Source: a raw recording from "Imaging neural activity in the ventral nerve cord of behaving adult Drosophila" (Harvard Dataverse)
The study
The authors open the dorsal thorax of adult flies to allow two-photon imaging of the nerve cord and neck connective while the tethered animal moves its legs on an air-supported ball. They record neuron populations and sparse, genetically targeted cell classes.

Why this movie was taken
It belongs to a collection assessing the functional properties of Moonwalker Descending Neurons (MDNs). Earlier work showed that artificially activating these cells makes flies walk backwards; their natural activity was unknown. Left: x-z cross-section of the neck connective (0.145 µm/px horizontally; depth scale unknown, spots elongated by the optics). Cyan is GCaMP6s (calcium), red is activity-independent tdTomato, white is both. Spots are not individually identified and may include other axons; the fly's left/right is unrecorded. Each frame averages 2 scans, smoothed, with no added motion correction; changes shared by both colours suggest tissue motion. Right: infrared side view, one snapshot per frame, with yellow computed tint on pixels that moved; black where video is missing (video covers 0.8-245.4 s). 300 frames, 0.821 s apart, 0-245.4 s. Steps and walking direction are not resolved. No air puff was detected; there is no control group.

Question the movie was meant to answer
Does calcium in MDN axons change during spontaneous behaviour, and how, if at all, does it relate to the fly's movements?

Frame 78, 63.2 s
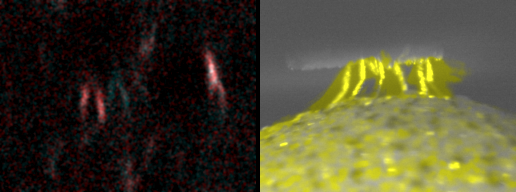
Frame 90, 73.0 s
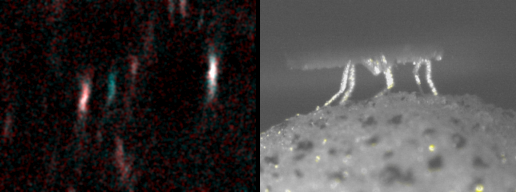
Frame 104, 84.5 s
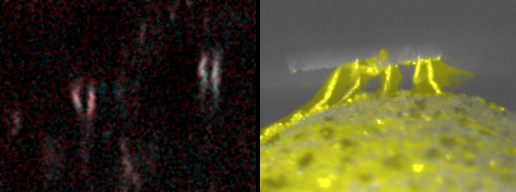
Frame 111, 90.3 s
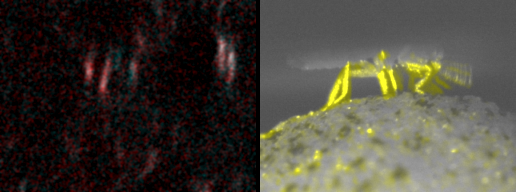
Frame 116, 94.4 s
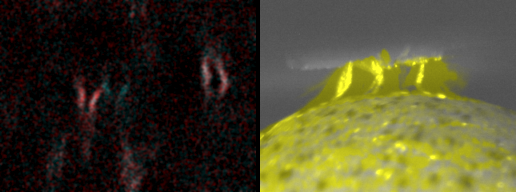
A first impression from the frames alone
Sustained vigorous walking may hold MDN calcium below its resting level. Seen: both main profiles are strongly tdTomato-weighted in the long moving stretches at 55-63, 99-106, 175-187 and 195-202 s. They recover part of the way at the stops near 65, 108.3 and 189.6 s. The recovery is proportional on both sides. Inference: MDNs may have tonic activity that is suppressed during one kind of walking, plausibly forward, so that competing forward and backward commands exclude each other. This is a different claim from bursts at stops, because the modulation is downward. Direction is unresolved, and sharper profiles at rest could bias the ratio.

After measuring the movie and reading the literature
Backward-walking neurons dim during long walking bouts
In all four trials from two flies, calcium in axons thought to belong to neurons that can trigger backward walking was lower during sustained walking than when the fly stood still, but what causes the drop, and whether it depends on walking direction, is untested.

What is not known comes first. Walking direction could not be recovered, there is no voltage or calcium-insensitive green control, and the spots are not individually identified. So "suppressed by forward walking" is untested.

Moonwalker descending neurons (MDNs) make a fly walk backward when driven. The source paper asked when they rise and found rises tied to brief backward walking. The first reader noticed the opposite sign: in long walking bouts both lateral profiles turn red, meaning low calcium relative to tdTomato.

The observation holds. The four named bouts have left/right ratios of 0.32-0.40/0.52-0.62; the three named stops reach 0.45-0.60/0.67-0.90. Alone this movie is only suggestive (p about 0.08-0.09). Across four trials from two flies, 14 of 15 testable rests exceed nearby sustained walking. In fly 1 the walking ratio is a third to under a half of that at rest.

Could processing have made it? The movies are display versions: two-scan means, smoothed, clipped and gamma-coded. Imitating motion on rest frames changed the ratio by at most 3%, and with an added floor clip at most 7%; sums that include saturated pixels agree. In fly 1 a medial profile in the same plane exceeds walking in only 3 of 9 rests. That control is not perfect, since its ratio rises with blur, but this is the wrong direction to explain the drop. In fly 2 a medial cyan spot also dimmed and could not be normalised, while faint fibres held steady. Raw scans were not available.

Is this a fall below rest, or are rests full of activity tied to stopping? Stops in fly 1 are followed by a large rise that decays. The cleanest case for a standing level is a single rest: trial 1315 opens with 22 s of quiet near 1, then drops to about 0.65 within 3 s of moving. After rests end the ratio is lower in 14 of 17 cases; three fail, one rest stays at 0.66, and main-movie rests vary from 0.55 to 0.86. So "resting level" is not fixed. Bursts also occur during movement: 26% of full-movement frames in the main movie exceed the rest median, but only 8 of 94 sustained-walk frames do. Slow, partial leg movement is also low, which argues against a strictly forward signal.

The nearest print result is larval: MDNs active in backward, not forward, crawling (PMC6097840). New here is a sustained walk-versus-rest drop in adult axons. The paper's analysis selects increases, though its unseen example traces might show it. The decisive test is the recorded ball velocity against raw ratios, then voltage recording.

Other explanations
1. Motion, sharpness, clipping or saturation bias, about 5%. For: tdTomato density is lower in walking. Against: synthetic motion and floor clip barely move the ratio, saturated-included sums agree, controls do not fall.
2. Rise at stopping (braking, bracing, withheld backward push, posture) plus slow GCaMP decay, with walking as the baseline: about 40% as main account, and surely part of it. For: stop-aligned rise in fly 1 peaking seconds after the stop, and 1310 falling from about 2.4 to 1.44 within rests. Against: the opening rest of 1315, one case.
3. Among accounts where walking lowers a standing level: loss of drive or an arousal change without inhibition, indistinguishable here from inhibition. For: ratio also low in slow or partial leg movement in 1315 (median 0.61; frames 176-220) and in the rest that follows, against a pure forward-walking signal.
4. Bleaching or drift, below 5% as cause: rests exceed walking on nearby frames; may lower late main-movie rests.
5. Lateral profiles not MDN, about 5%: bilateral tracking matches the paper's pair (r=0.93), but spots are unlabelled.

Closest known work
Nearest: PMC6097840 (opened, passages): larval MDNs show CaMPARI conversion in backward, little or none in forward crawling. Same direction; differs in being larval, integrated over 30 s, with no rest comparison in the passages read. PMC6197219 (opened): same data and axons, rises with backward walking only. Left as new: in adults, a sustained walk-versus-rest drop.
PMC8298091 (opened, passages): adult MDN-Pair1 circuit; Pair1 activation arrests forward walking, the reverse direction of control.
PMC7710706 (opened, passages): MDN switches leg circuits from rest or forward to backward; activation only in passages read.
PMC11446846 (opened, passages): FG/BB halt neurons spare MDN backward walking; no MDN recording in passages read.
PMC9605690 (opened, passages): DN population imaging, most encode walking, fewer rest; MDNs not singled out in passages read.
PMC10168698 (opened, passages): serotonergic neurons inhibited during walk; other class, same kind of effect.
PMC11186778 (opened, one search term): no native MDN activity in passages returned.
PMC13001486 (opened, passages): MDNs are electrically coupled; no walking-state recording in passages read.

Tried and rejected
Ball direction from texture matching failed at walking speed (7 usable displacements in the main movie; 37 in 1315, mostly small), so forward vs backward is untested. Sharpness, floor-clip and saturation explanations were tested and did not account for the drop. The medial cyan spot of the main movie was tried as a control; its GCaMP also fell (55.6 to 35.2) with too little tdTomato to normalise. It went against a clean control in fly 2, and may be another MDN axon or lost by motion. In 1503 the medial region fell less (60.6 to 53.1, unnormalised). The fly 1 medial ratio is itself sharpness-dependent (rank correlation -0.80 and -0.69), rising when blurred, and in 1315 is slightly higher in walking (1.00 to 1.11): opposite in sign to the lateral drop, but not a perfectly flat reference. A pure stop-burst account was judged insufficient on one opening rest, so it is kept as a strong rival.

